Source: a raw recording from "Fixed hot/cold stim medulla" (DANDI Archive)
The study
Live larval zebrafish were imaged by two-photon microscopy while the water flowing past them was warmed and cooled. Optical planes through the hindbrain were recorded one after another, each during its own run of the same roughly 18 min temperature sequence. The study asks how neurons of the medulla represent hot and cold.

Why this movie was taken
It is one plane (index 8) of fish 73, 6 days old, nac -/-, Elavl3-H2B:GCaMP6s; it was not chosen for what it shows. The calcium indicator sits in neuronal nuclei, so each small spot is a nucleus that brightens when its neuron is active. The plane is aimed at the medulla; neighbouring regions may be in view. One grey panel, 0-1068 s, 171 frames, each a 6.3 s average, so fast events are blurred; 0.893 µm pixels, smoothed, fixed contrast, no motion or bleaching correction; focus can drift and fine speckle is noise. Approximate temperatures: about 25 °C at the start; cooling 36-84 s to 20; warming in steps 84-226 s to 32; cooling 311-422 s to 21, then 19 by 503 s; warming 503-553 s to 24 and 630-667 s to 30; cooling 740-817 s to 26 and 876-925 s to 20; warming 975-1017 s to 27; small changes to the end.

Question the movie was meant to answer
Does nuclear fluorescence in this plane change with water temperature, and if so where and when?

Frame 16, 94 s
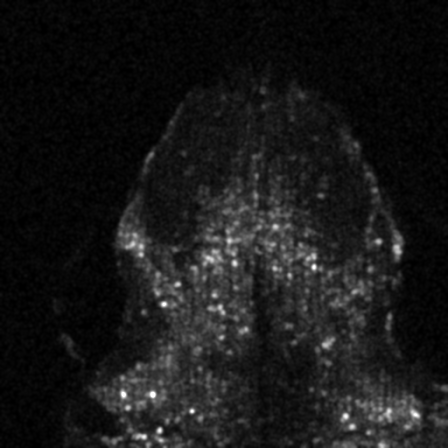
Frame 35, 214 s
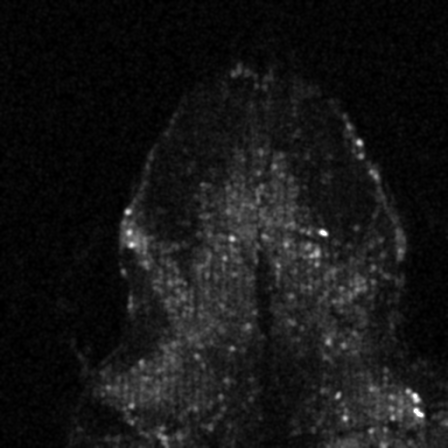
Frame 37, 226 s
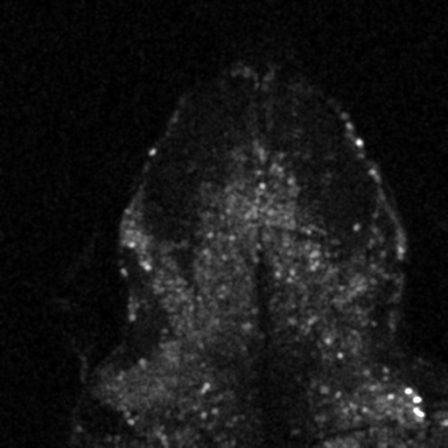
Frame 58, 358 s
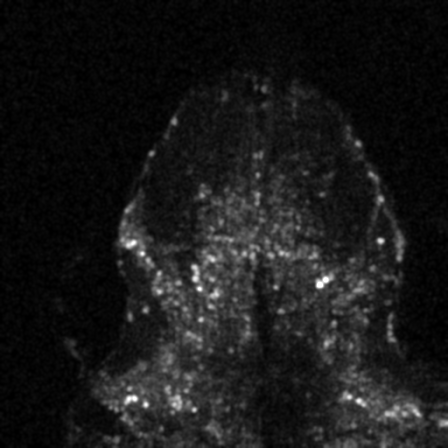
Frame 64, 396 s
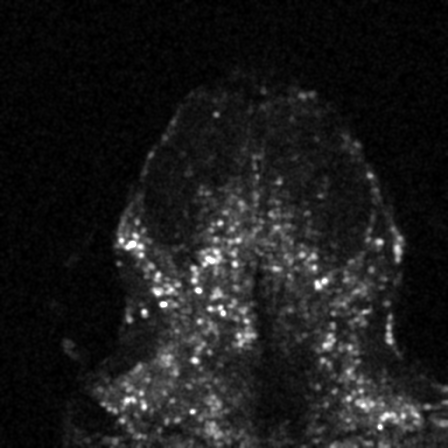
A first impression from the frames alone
Warming seems to switch the cold population off while the water is still cold. Seen: the population rise falls to about a fifth by 94 s and a seventh by 528 s, and to about a tenth by 993 s. It keeps half or more of its peak rise through the long cold holds. If the 503-553 s ramp is even, water at 528 s is only about 21.5 °C, a temperature at which the same plane is near its maximum during cooling. Adaptation to cold is slow (tens of seconds), but the loss on warming takes one to a few frames. Inference: a pure cold-level code cannot produce this. Warming may actively suppress these neurons, or cold-excited afferents may fall silent as soon as temperature rises. A depth change that accompanies warming is the main alternative, since margin structures also change.

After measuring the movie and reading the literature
Cold-driven hindbrain cells fade early during rewarming
In larval zebrafish, hindbrain neurons that light up in cooling water lose part of their response during a long cold spell and most of the rest within tens of seconds of rewarming, at temperatures where they were bright on the way down; slow adaptation can account for this, and no active "off" signal has been shown.

The fish's hindbrain contains a large set of neurons whose nuclei brighten as water cools; in this plane 284 of 557 detected nuclei qualify. The first reader noticed that they seem to fall silent when warming starts, while the water is still cold.

What is seen. After the long cold hold the population is at 0.96 just before rewarming and 0.25 by 531 s, at about 21.9 °C; on the way down, at 21.7 °C, it was 2.25. At about 21.5 °C, 249 of 284 nuclei are brighter on cooling than on warming, and 870 of 1,002 across all six movies and three fish. Fish 90 changes depth visibly and counts for little. The picture is less uniform elsewhere. Without lag correction the difference is present in five of six movies in the third episode and only two of six in the brief first episode; with an assumed 8 s lag it appears in all. Loss is graded, with half gone after 7 to 23 s and 1.2 to 4.5 °C of warming. It is not a switch at onset.

Imaging artefact is unlikely as the main cause. The plane does move with temperature, but non-responding nuclei barely change and cold nuclei remain locally visible. Averaging 6.3 s and a slow nuclear indicator would hold the signal up on warming, not pull it down.

What is inferred. A fixed cold-level code predicts unseen episodes worse than level plus slow adaptation in five of five movies tested, and adding warming-driven suppression to the adaptation model gives no held-out gain in any (change -0.008 to +0.002). So adaptation during the hold plus falling cold drive is the simplest account. It is not proven. In the main movie, rate-based models predict as well as adaptation (0.247 to 0.249 against 0.255); the level model does better than adaptation on the first episode in three of five movies; and fish 85 is poorly predicted by every model. I had read the brief first episode as a control favouring adaptation, but its sign depends on lag and I withdraw it. Whether warming also inhibits these cells, and whether adaptation sits in skin afferents or hindbrain, is untested.

Adapting cold responses and silence on re-heating are known in mouse cold-sensitive nerve endings, where desensitisation was proposed as the cause of this hysteresis (PMC4591370). Cold-responsive neurons in mouse spinal cord also adapt in held cold (PMC8374708). No paper for this dataset was found. What remains new is only the example: a zebrafish hindbrain population.

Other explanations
1. Warming actively suppresses the cells, or afferents fall silent when dT/dt > 0, as a needed extra component: about 0.2. For: decay shortens from 55-166 s in holds to 5-20 s on warming after the long holds; lag-corrected hysteresis also appears in the brief episode; in-sample rate fits. Against: no held-out gain from a warming term on top of adaptation (0 of 5 movies improve by more than 0.01); loss is graded over 1.2 to 4.5 °C and 7 to 23 s. Half-loss follows neither a constant temperature (within-movie SD 0.2-1.2 °C) nor a constant rise (0.15-1.06 °C), so that test is undecided.

2. Mixed phasic (cooling-rate) and tonic cells losing drive: overlaps with adaptation and not separated here. Cooling rate alone matches adaptation in main (0.247 vs 0.255) and is worse in the other 4 of 5. Hold-keeping nuclei show little hysteresis in main, other2 and other3 but clear hysteresis in other4 and other6.

3. Depth change as the main cause: about 0.08. For: in main, position and texture follow temperature. Against: drift has a different relation to temperature in other2 and other5 with the same episode 2 effect; non-responders change little; cold nuclei stay visible locally in 60-84% against 30-44% for offset points.

4. Thermometer lag: about 0.05 as the main cause. The fish would have to lead the probe by 11 to 29 s to collapse episode 2, but the episode 1 peak is within about 5 s of the temperature minimum in 5 of 6 movies (fish 90 is 12 s late).

5. Indicator temperature dependence: cannot give different brightness at equal temperature (inference).

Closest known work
NEAREST: PMC4591370 (opened): mouse cold-sensitive nerve endings, recordings and model. Cooling raises firing, re-heating stops it for seconds, and slow TRPM8 desensitisation is proposed as the basis of change detection and hysteresis. Same: direction of hysteresis, early loss on re-heating, adaptation as cause. Differs: mouse, periphery, electrophysiology. Left as new: only that a central population in larval zebrafish hindbrain does the same over minutes-long ramps.

PMC8374708 (opened): mouse lamina I projection neurons; cooling responses decline in stable cold held for more than a few seconds and encode end temperature. Differs: spinal cord, faster ramps; matched-temperature rewarming is not analysed in the passages read.

PMC4843090 (opened): review; insect cold receptors are excited by cooling and inhibited by warming.

PMC4851551 (opened): Drosophila larval cool cells rise on cooling and fall on warming.

PMC2217380 (cited in PMC4591370): not in the open collection, not read.

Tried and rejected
Pure level code. Thermometer lag. Global dimming or bleaching. Brief cold episode as a natural control for adaptation: dropped, because its sign depends on the assumed lag. Constant-temperature versus constant-rise test: undecided. Texture correlation as depth control: ambiguous in main, so local visibility was used as well. Fish 90 was not modelled because its plane jumps in depth.

PROCESSING: each frame averages 15 raw frames (6.3 s) with smoothing and a nuclear indicator. This delays and slows changes, so it would keep the signal high on warming and blur any fast shut-off; it cannot create the lower warming limb, but it does make episode 1 and the exact loss speed uncertain. Temperature is piecewise approximate.

